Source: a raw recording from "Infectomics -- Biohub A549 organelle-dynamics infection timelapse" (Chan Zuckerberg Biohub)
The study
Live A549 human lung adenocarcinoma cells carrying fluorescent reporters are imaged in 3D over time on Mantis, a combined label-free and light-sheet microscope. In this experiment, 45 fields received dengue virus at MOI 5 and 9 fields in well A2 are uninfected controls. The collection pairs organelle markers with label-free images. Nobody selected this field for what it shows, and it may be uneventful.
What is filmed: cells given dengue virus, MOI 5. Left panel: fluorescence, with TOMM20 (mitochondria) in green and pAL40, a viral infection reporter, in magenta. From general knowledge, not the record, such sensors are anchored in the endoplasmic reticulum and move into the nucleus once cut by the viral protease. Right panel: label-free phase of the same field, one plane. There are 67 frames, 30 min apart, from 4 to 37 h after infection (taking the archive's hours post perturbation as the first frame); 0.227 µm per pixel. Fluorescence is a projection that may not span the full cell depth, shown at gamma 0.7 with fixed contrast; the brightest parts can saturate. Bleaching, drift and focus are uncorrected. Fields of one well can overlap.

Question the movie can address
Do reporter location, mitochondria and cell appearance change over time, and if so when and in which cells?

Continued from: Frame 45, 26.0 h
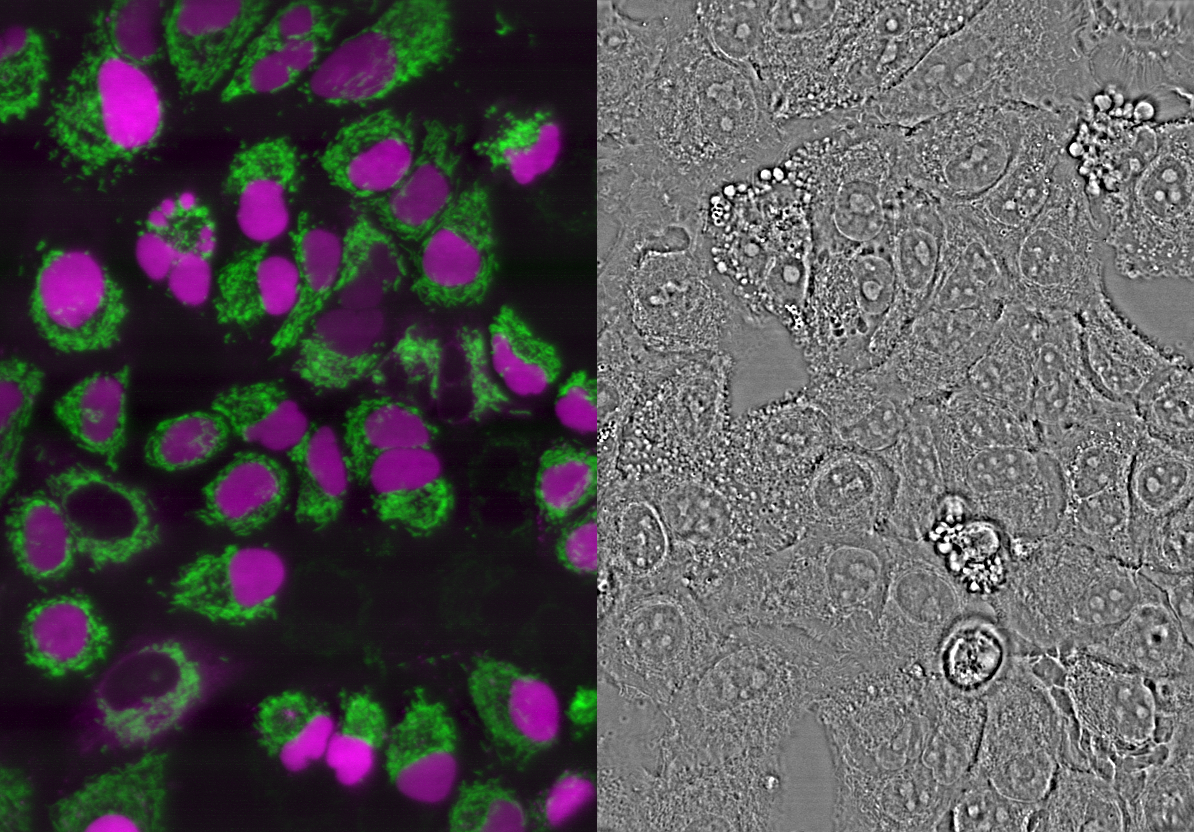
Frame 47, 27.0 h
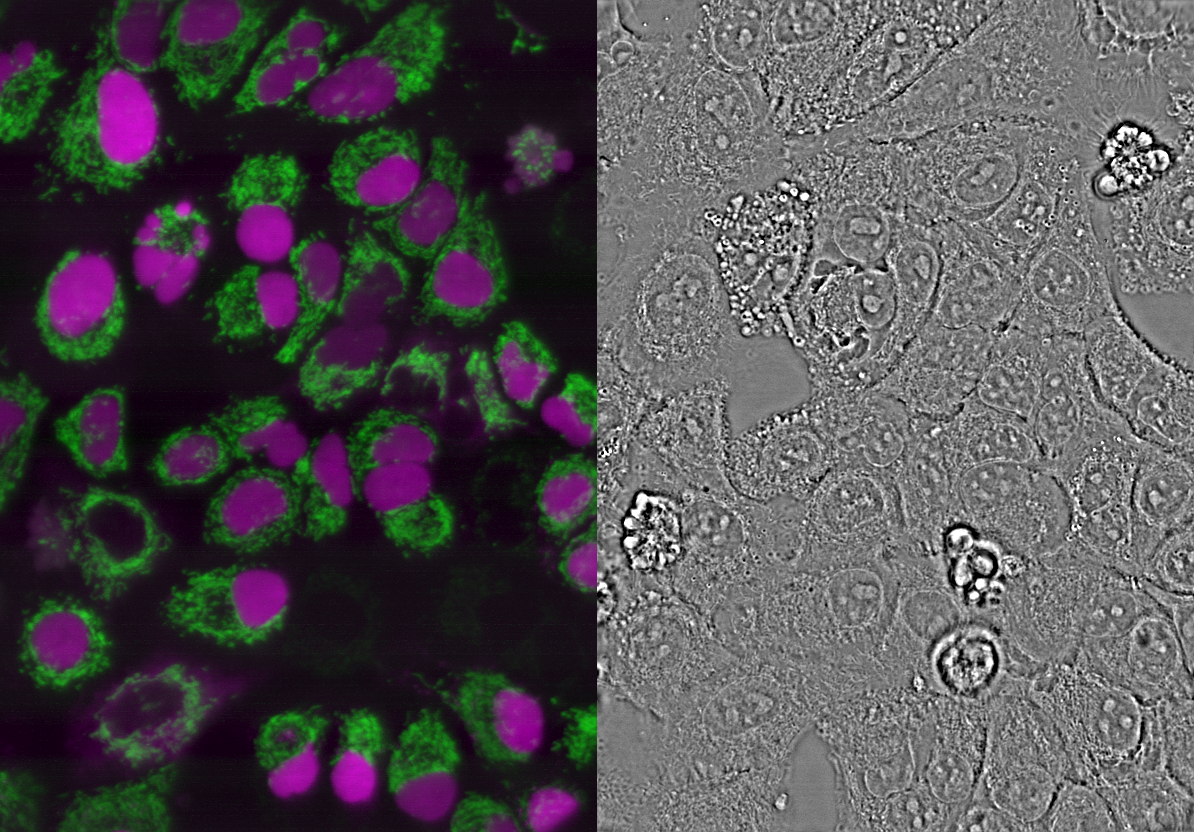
Reporter-positive cells are now dying quickly, and two complete a similar collapse here. The upper-right cell's nuclear reporter splits into small lobes by 26.5 h, and by 27.0 h both reporter and TOMM20 have faded in a compact, blebbed body. Nuclear fragmentation strengthens the case for apoptosis. In the lower-left pair, the positive cell still has an intact nucleus at 26.0 h, then becomes a refractile, blebbing mass by 26.5 h that retains only faint reporter haze by 27.0 h. Leakage through ruptured membranes or proteolysis probably explains the loss, although lifting out of the imaged depth could contribute. Its dark-nucleus neighbour survives with threaded mitochondria. That contrast fits infection-linked death, but two cells cannot prove it, and unlabelled cells die too.

The vesicle-filled cell contracts further, its reporter lobes drawing together, while a positive neighbour develops clefts or vacuoles along its margin but keeps an intact nucleus and mitochondria, so it is perhaps detaching or stressed. The surviving positive cells still mostly retain threaded mitochondria, which argues against gradual network fragmentation as a common warning of death.

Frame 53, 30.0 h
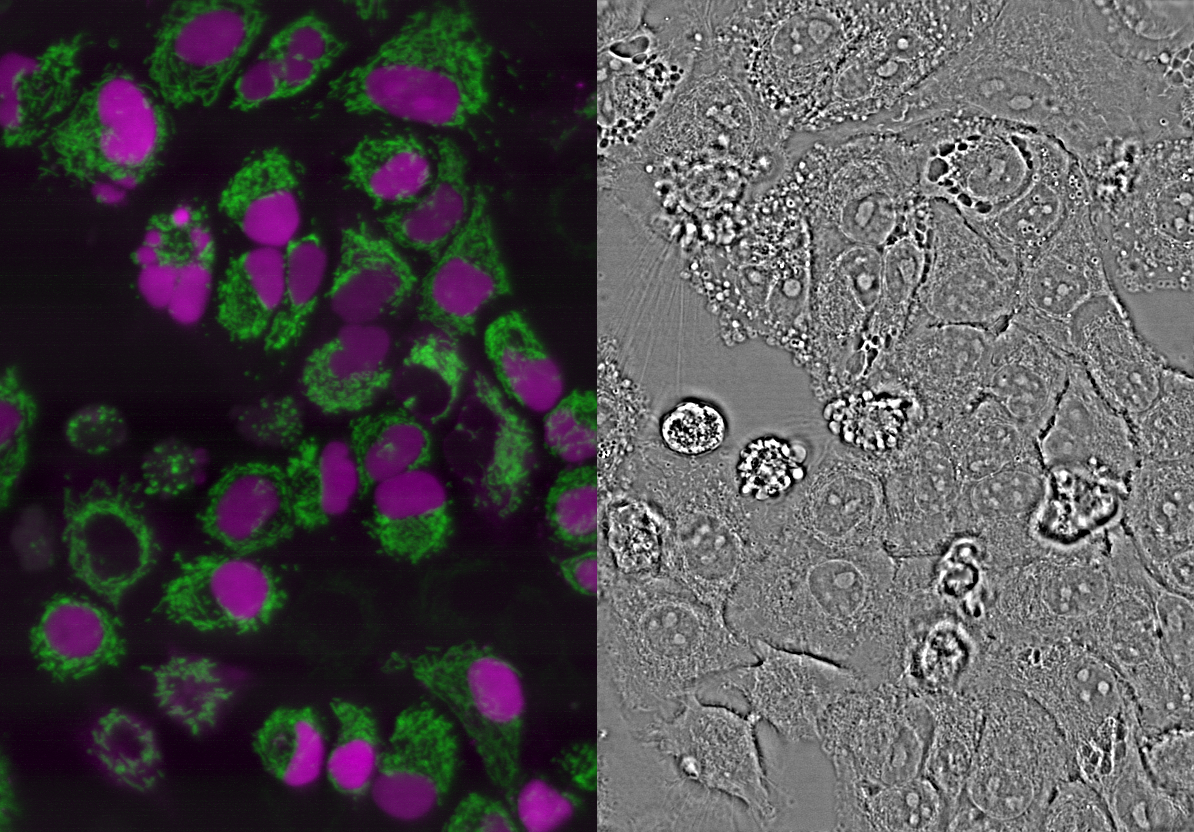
Death now runs through a group of adjacent reporter-positive cells beside the gap, one after another. The first, smooth at 27.0 h, is a blebbing body by 27.5 h; two neighbours follow by 29.0 and 30.0 h. Each loses its nuclear reporter within about an hour while TOMM20 breaks into scattered puncta or fades. Apoptosis with failing membranes fits this, with asynchronous infection or signals from dying neighbours perhaps setting the sequence. A larger positive cell is intact at 29.5 h, but by 30.0 h its place holds only retraction fibres leading to a blebbing body with a trace of reporter, so it probably collapsed too.

The cell with cytoplasmic reporter and a dark nucleus instead divides between 29.5 and 30.0 h into two dark daughters. By contrast, the central pair born dark at 19.0 h keeps filling: their nuclei now hold about three times the reporter of neighbouring dark nuclei, while the pair born at 23.0 h stays dark. Darkness can therefore be delayed entry rather than lasting protection.

A barely labelled cell at the right blebs from 28.0 h and contracts. The vesicle-filled cell keeps its bright lobes, so they are not rapid apoptotic fragments. Margins around one positive cell vacuolate from 29.0 h, yet most survivors keep mitochondrial networks.

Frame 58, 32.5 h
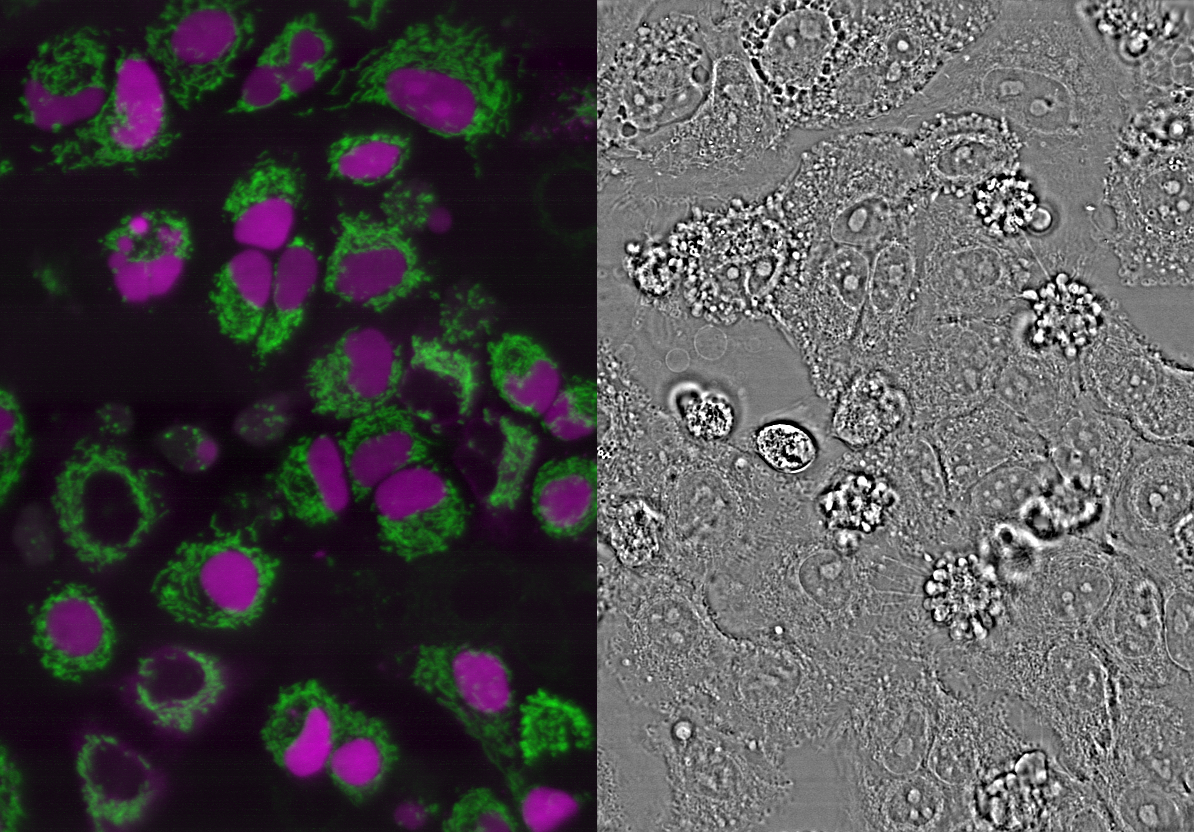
Death accelerates among reporter-positive cells, with three collapsing in the last half hour alone. A positive cell beside the gap goes first, intact at 31.0 h and blebbing around reporter fragments by 31.5 h. Another cell at the upper-right edge rounds at 31.5 h and becomes a mass of blebs by 32.5 h. Two upper-central neighbours and one of the lower-centre cells are still spread at 32.0 h, then are blebbed bodies at 32.5 h with only residual reporter and, in the upper two, punctate TOMM20. Their networks look threaded until then, so an abrupt execution step, probably apoptosis, fits better than slow mitochondrial decline. These three had dim to middling nuclei and brighter neighbours outlive them, yet two of the brightest cells died by 26.0 and 30.0 h, so nuclear reporter intensity doesn't set the order.

The dark-born lower-left daughters respread by 31.0 h and stay dark within mitochondrial rings, their reporter cytoplasmic, as expected without cleavage. Death still isn't confined to visibly positive cells: a barely labelled lower-sheet cell also appears to bleb on retraction fibres at 32.5 h.

The marginal vacuoles around an upper-central cell largely disappear by 31.0 h while it survives, so they are reversible stress or loosened contacts, not committed death.

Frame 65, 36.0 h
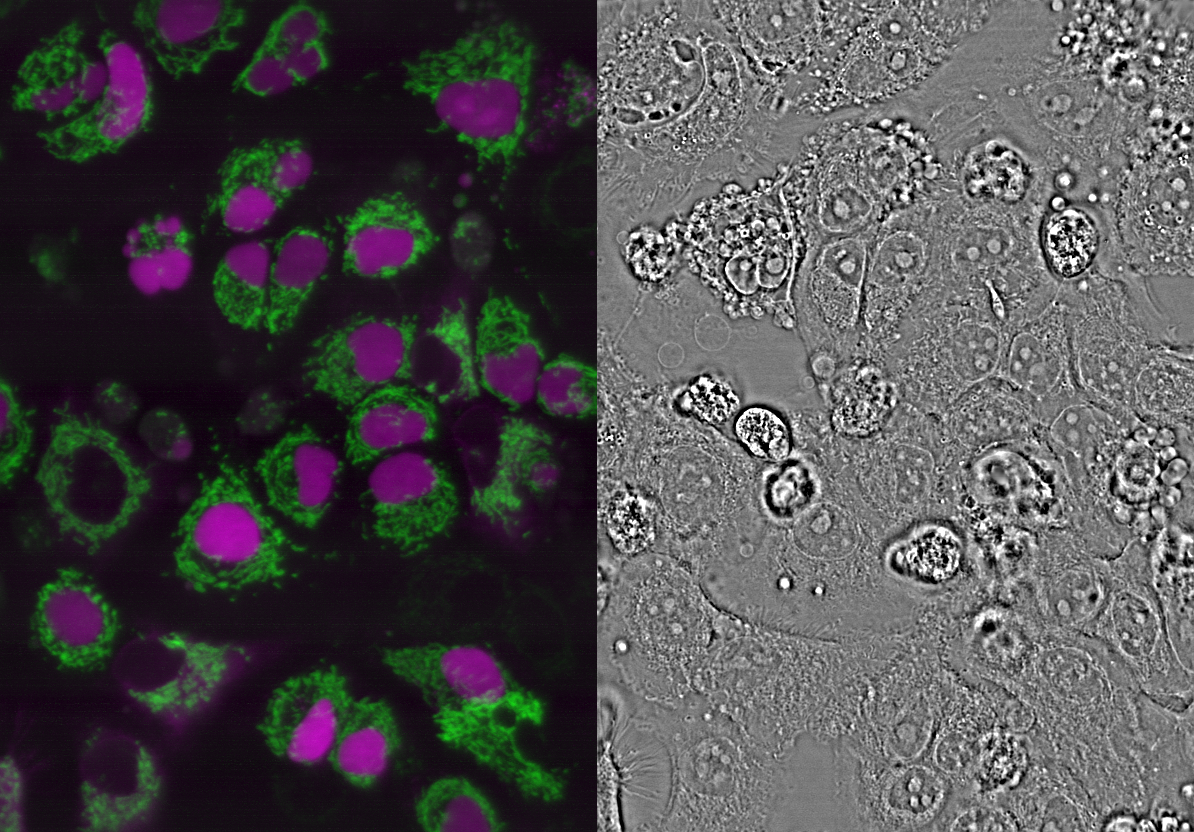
Infected-looking cells keep dying, while the earlier corpses pass into a later stage. Two reporter-positive cells, one in the upper centre and one at the right edge, keep intact nuclei and mitochondria until 35.5 h. By 36.0 h the right-edge cell is a blebbing body that has lost its nuclear reporter, and the upper-central cell has begun to bleb around a shrunken, dimmer nucleus. The strongly positive lower-right cell also loses its nuclear signal after 35.0 h, probably by the same collapse, though the field edge hides it.

The blebbed bodies of 32.5 h smooth into compact, refractile spheres or ovals by about 34 to 35 h, with the upper one briefly trailing a tether. Their few TOMM20 puncta fade, fitting apoptosis that ends in secondary necrosis.

The vesicle-filled cell contracts and loses much of its TOMM20, yet its reporter lobes persist. It now shows two round nuclei, each with a nucleolus, so at least two of those lobes are probably whole nuclei. Dark-nucleus cells survive, and a reporter-dark lower-right cell spreads its threaded mitochondria. Uninfected fields stay free of collapsed cells over these hours, which strengthens infection as the cause of the deaths, but surviving positives still have networks.

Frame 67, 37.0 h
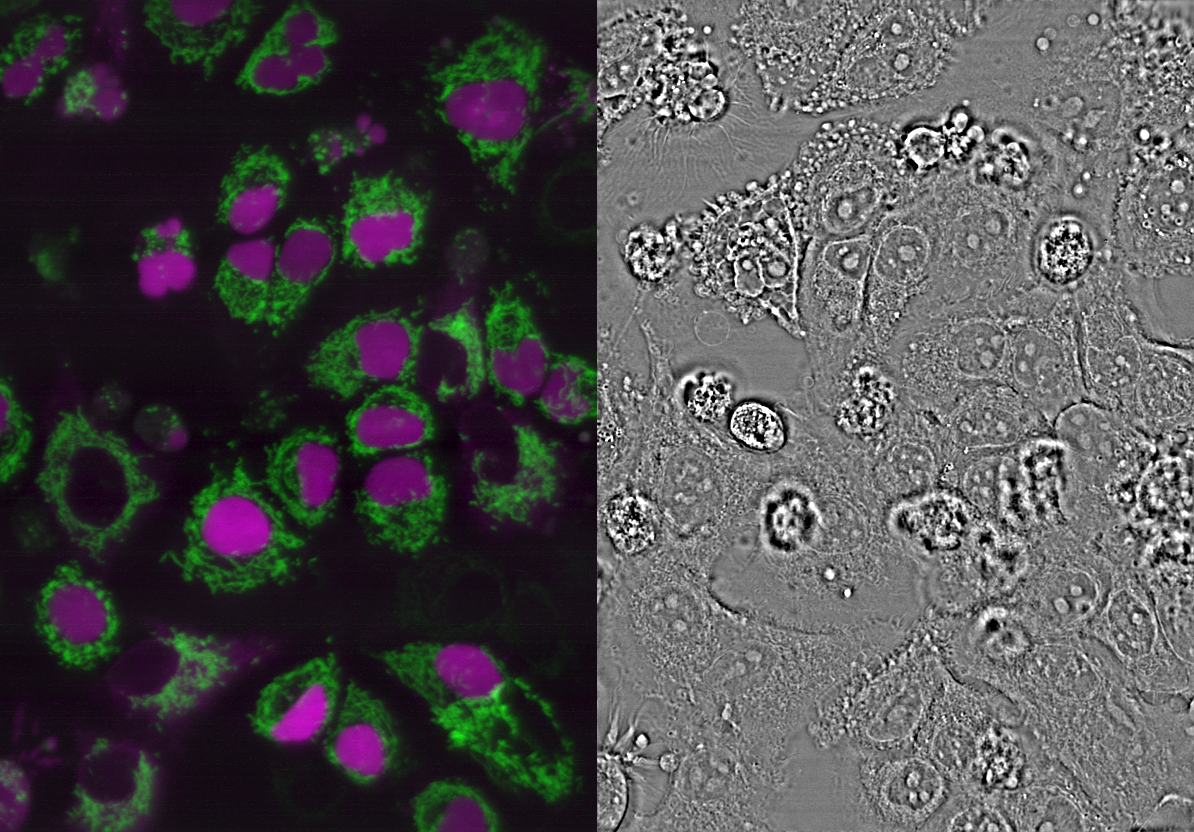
Reporter-positive cells are still dying abruptly as the movie ends, each beside a neighbour that survives. The upper-left cell has a smooth, crescent-shaped nucleus and a networked TOMM20 signal at 36.0 h. By 36.5 h it is a blebbing body with lobed reporter, and by 37.0 h the reporter has dimmed and spread while mitochondria clump amid retraction fibres. This fits apoptotic nuclear breakup followed by leakage. The upper-central cell that was blebbing at 36.0 h has collapsed by 36.5 h; its TOMM20 becomes punctate and its remaining reporter sits in small lobes by 37.0 h. Its positive partner keeps an intact nucleus and threaded mitochondria.

A cell at the lower-left edge stays round on retraction fibres, with reporter dispersed among short mitochondria, so it is probably in mitosis even now. The vesicle-filled cell retains its reporter lobes, while a lower positive cell's nucleus flattens into a half-moon against crowded mitochondria. Dark-nucleus cells survive. Over the movie, nuclear reporter therefore precedes many deaths, with mitochondrial networks failing mainly at collapse. Neither nuclear reporter nor such collapse appears in two uninfected fields, so infection is the likely cause of both, although barely labelled cells that died cannot be classified.

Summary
Dengue translates its genome at the endoplasmic reticulum, where its protease probably cuts pAL40, freeing reporter to enter the nucleus. At 4 h the reporter was mainly cytoplasmic, with nuclei at about two-thirds of its level, and mitochondria formed threads. Cells kept dividing; their mitochondria shortened in mitosis and became threads again in spread daughters. Reporter began entering one flat nucleus at about 8 to 9 h, at least one more by 10.5 h, several by 12 to 13.5 h, and most labelled cells by 18 h, when typical filled nuclei held about five times the cytoplasmic level. A similar sensor in other dengue-infected cells starts at about 8 h and is half-filled at about 14 h (PMC9640912). Positive cells still entered mitosis, dispersing the reporter and refilling daughter nuclei within about an hour. One pair of daughters born dark at 19 h filled slowly from about 24 h. A reporter-dark cell died at 19 to 19.5 h. From 26 h, at least a dozen reporter-positive cells collapsed, blebbing and losing reporter and TOMM20 signal, probably by apoptosis; some barely labelled cells also died. By 37 h corpses lay among surviving positive cells, most with networked mitochondria, and a few dark-nucleus cells.

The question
Largely answered. Reporter location clearly changes: compare 4.0, 9.0, 13.5 and 18.0 h, with spread, undivided cells filling. Two uninfected fields never show it, even after mitosis, so cleavage in infected cells is the best reading. Dark nuclei at 18.0, 26.0 and 37.0 h show it is not universal. Cell appearance changes through division, reversible blebbing and, mainly from 26.0 h, collapse of many positive cells (26.0 to 27.0, 27.5 to 30.0, 31.5 to 32.5 and 35.5 to 37.0 h); uninfected fields sampled from 21.5 to 37 h have no such corpses. Mitochondria fragment in mitosis and at death, and crowd against some nuclei, but show no shared earlier breakdown. Without a viral stain, infection of individual cells, especially unlabelled ones, remains unproven.

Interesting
1. Darkness can be a delay. Daughters born dark at 19.0 h filled with no further division, about fourfold by 35.5 h, while a pair born at 23.0 h stayed dark to 37.0 h. Uninfected divisions left daughter nuclei dark, so mitotic trapping is unlikely; late infection, perhaps by virus from neighbours, or slow replication could explain it. Confidence is high for the rise, low for its cause. Blocking later spread and staining double-stranded RNA in tracked lineages would separate them.

2. Mitochondria stay networked until abrupt collapse, and reporter brightness does not predict order: two of the brightest nuclei were lost by 26.0 and 30.0 h, yet equally ordinary and dim ones died between and after them while brighter cells survived. Death may depend on a late threshold or neighbour signals. Confidence is moderate for timing, low for mechanism. Caspase and membrane-potential reporters, with caspase inhibition, would test this.

3. Some positive nuclei become indented against crowded mitochondria. The vesicle-filled cell keeps several reporter bodies from 13.5 to 37.0 h, at least two of them probably whole nuclei. Replication membranes or a perinuclear cytoskeleton, which gathers in Zika-infected cells (PMC10766649), could press on nuclei, but notched nuclei also occur in uninfected cells here. Deformation is clear, its viral cause uncertain. Lamin, ER and double-stranded RNA imaging in infected and control cells would test it.

